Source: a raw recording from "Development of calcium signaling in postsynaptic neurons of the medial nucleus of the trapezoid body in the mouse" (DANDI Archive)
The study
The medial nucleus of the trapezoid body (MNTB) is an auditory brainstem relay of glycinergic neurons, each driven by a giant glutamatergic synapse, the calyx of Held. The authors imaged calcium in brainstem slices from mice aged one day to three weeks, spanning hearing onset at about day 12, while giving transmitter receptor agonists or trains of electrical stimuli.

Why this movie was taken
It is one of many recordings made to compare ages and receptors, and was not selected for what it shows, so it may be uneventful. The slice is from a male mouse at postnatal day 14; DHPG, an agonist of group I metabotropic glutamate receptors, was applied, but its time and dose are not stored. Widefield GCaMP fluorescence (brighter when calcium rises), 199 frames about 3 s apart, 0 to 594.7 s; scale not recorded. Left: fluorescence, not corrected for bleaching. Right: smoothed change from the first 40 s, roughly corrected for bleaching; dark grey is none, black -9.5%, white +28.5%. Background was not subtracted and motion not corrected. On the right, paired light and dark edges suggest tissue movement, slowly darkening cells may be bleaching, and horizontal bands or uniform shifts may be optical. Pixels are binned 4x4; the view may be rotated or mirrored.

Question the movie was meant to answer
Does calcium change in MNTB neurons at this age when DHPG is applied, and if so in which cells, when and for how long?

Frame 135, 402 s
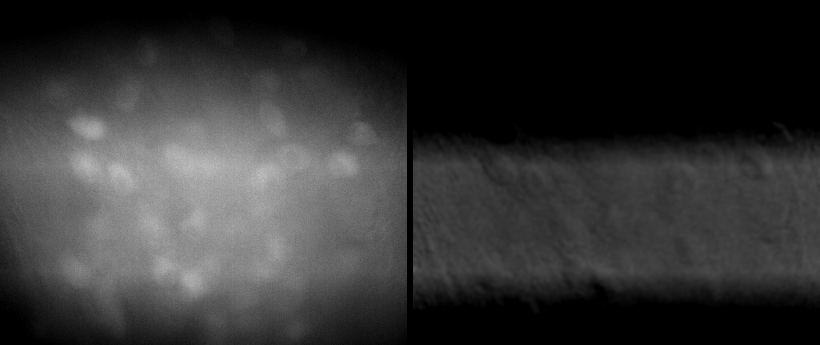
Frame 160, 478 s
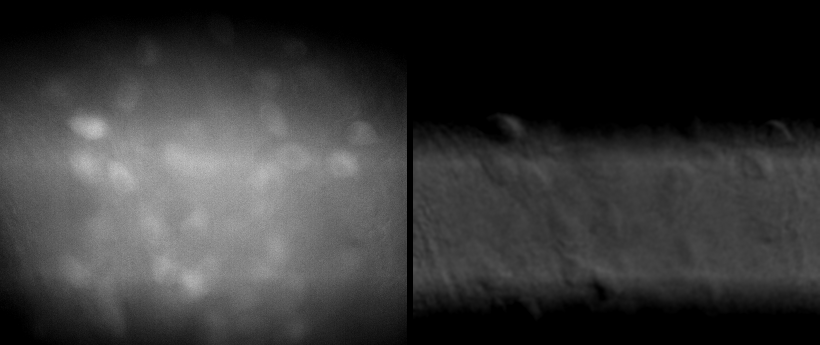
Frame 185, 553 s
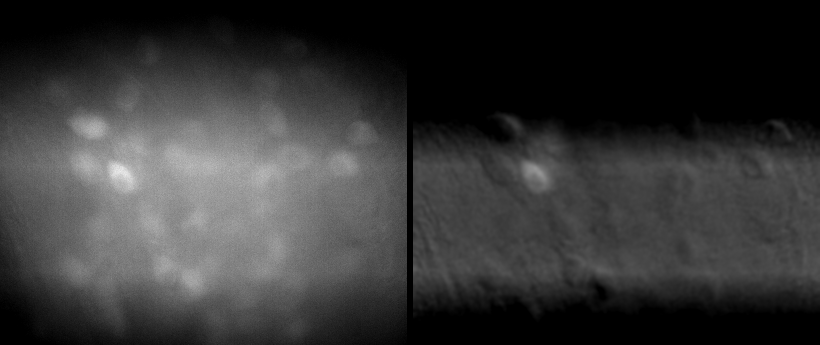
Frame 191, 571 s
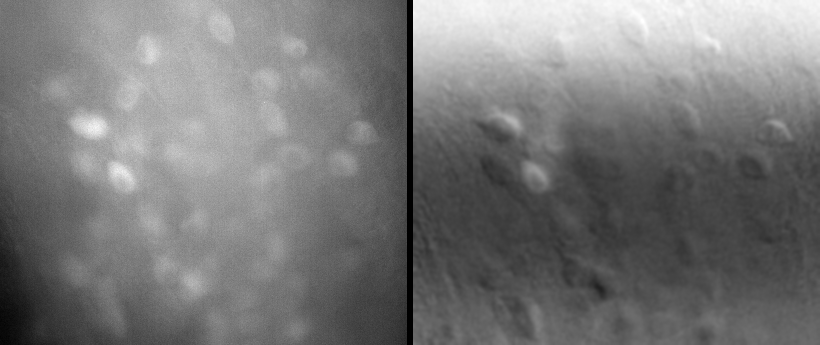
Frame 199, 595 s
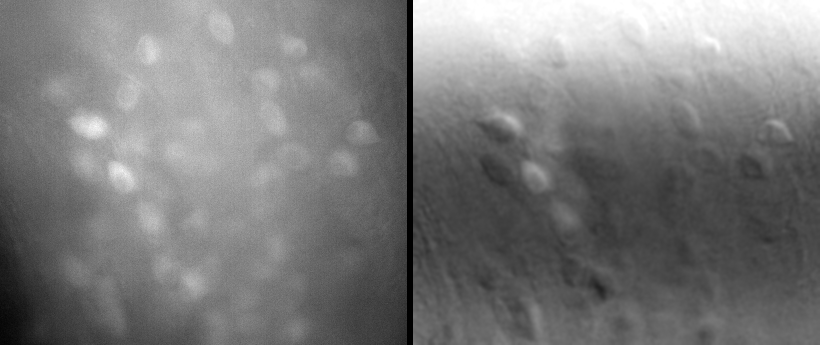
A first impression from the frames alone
Sustained calcium rises recruit neighbouring somata one after another, at near-regular steps of over a minute. Seen: the bright soma rises from about 390 s (half-size about 423 s), the neighbour rises in a sustained way from about 463 s (half-size about 505 s), and the third soma from about 556 s, still climbing at 595 s. The two soma-to-soma steps are of similar length and take similar times, about 80 s and at least 75 s. Most other visible somata stay flat or darken. Established: a bath agonist acting directly should recruit receptor-bearing cells across the field within the wash-in time, and spreading depolarization moves far faster. Inference: a slow local process (potassium, glutamate, a glial signal or spreading injury) or chance ordering of stressed cells fits better than a uniform DHPG response. Three cells cannot prove propagation.

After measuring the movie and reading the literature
Slow calcium rises in three neighbouring auditory neurons
In one brainstem slice from a two-week-old mouse, three neighbouring auditory neurons and a blurred patch between them brightened slowly, one or two at a time over about three minutes while most others stayed quiet, but tests of the order do not show that a signal passed between them.

Propagation is not shown. Three somata plus one diffuse patch of 26 measured regions rise late in one movie, and no blocker, no-drug control or drug time is available to test a cause.

What is seen: after registration and local background correction, the bright soma (B) reaches half-rise at about 423-433 s, its neighbour (N) at about 500 s and the third soma (T) at 577-580 s or later. N and T brighten across the soma after local re-registration. Most other regions are flat or fade. The rises are not all sustained: B loses more than half of its gain and N begins to fall.

Three details weaken the idea that B started a travelling signal. N has a small transient peaking at 381 s, before B's clear rise. The patch D between them half-rises with N. Three somata as near as N, or nearer, do not rise comparably.

Order was tested by permutation. Three cells cannot give p below 0.33. With D the result depends on the timing used: p = 0.042 by onset, 0.17 by half-rise, and 0.29 if N's transient is its onset. Clustering is firmer but post hoc: p = 0.038 among 26 regions and 0.029 among 35 automatic spots. If the drifting regions R5 and R6 are counted, clustering disappears (p = 0.51); they look like moving rims, yet R5 passes the amplitude threshold.

Of five other movies, the P21 one has clustered single-soma rises (6 of 46, p = 0.002, post hoc) at scattered times with no order (p = 0.69). The ordered version repeats in none; four were screened only coarsely.

No time projection or averaging made the sequence: all 199 frames were used, from one widefield plane binned 4x4. Out-of-focus light can explain D, and the excerpt ends while T is climbing. Early saturation and shape change make B's amplitude less secure.

My best reading, inferred, is separate slow calcium loading of a few vulnerable or excited neurons in a shared patch (about 0.55). A minority-cell DHPG effect (about 0.2) is compatible with the source paper's 2 of 10 spiking cells. A slow local signal stays possible (about 0.2). The nearest opened paper, PMC11232372, already describes calcium-filled neurons in injured cortical slices; what remains is the one-by-one timing in MNTB. The source paper does not describe it in the passages read. Longer recording with a viability dye, blockers and no-drug controls would decide.

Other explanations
(1) Local signal passing or diffusing (potassium, glutamate, glia, spreading injury) at about 0.4 um/s: about 0.2. For: clustering, similar steps, p = 0.042 with D by onset. Against: 3 nearer somata skipped, N's transient before B, D half-rising with N rather than between B and N, other order tests p = 0.17-0.42, no order in 5 other movies. Decisive test (blockers) cannot be run here.
(2) Cell-selective DHPG effect, by store release or presynaptic mGluR5 driving spikes: about 0.2. For: the source paper cites spikes in 2 of 10 cells at 2-3 weeks, compatible with 3-4 of 26 here. Against: if the drug came at the time suggested by changes in two or three other movies (about 180-340 s), the rises come late and T starts about 555 s; but drug time here is not stored, so this is inference.
(3) Focus, drift or dark-band artefact as sole cause: about 0.05. Against: N and T brighten across the soma after local registration, in complete frames. It may contribute to B's rim and explain R5 and R6.
(4) Spreading depolarization: under 0.02, as it moves at mm/min and recruits all neighbours (established knowledge).

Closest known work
Nearest opened: PMC11232372 (keyword passages). Acute neonatal mouse neocortex slices (P8-12) contain GCaMP-filled neurons with tonically high calcium, more near the injured surface and with longer incubation. Same: individual calcium-loaded neurons in GCaMP slices, linked to slice trauma. Differs: cortex, counts over incubation time; the passages read show no one-by-one onset over minutes, no MNTB, no DHPG. What is left as new: the time course of 3 neighbouring MNTB somata (plus a patch) loading in turn, in one slice, cause untested.
PMC13679670 (opened): same preparation and drug, averaged transients and occasional spikes; no sequential recruitment in the passages read.
PMC9313431 (abstract only): delayed calcium deregulation in cultured cortical neurons under 100 uM glutamate.
PMC5583756 (abstract only): calcium wave then neuronal overload in zebrafish brain after cardiac arrest; whole brain, in vivo.

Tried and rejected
Drift, focus and dark bands as sole cause. Automatic traces in the main movie were spoiled by dark bands, so hand-placed ROIs were used; automatic spot positions were used only for the clustering check. R5 and R6 passed the amplitude threshold but look like rims. Propagation order: permutation tests run in the main and P21 movies, mostly negative; with three somata p cannot go below 0.33. Six-cell clustering including R5 and R6 disappears (p = 0.51). Literature searches for MNTB mGluR, gap-junction or slow-wave precedents gave no sequential MNTB recruitment in the titles and openings returned.

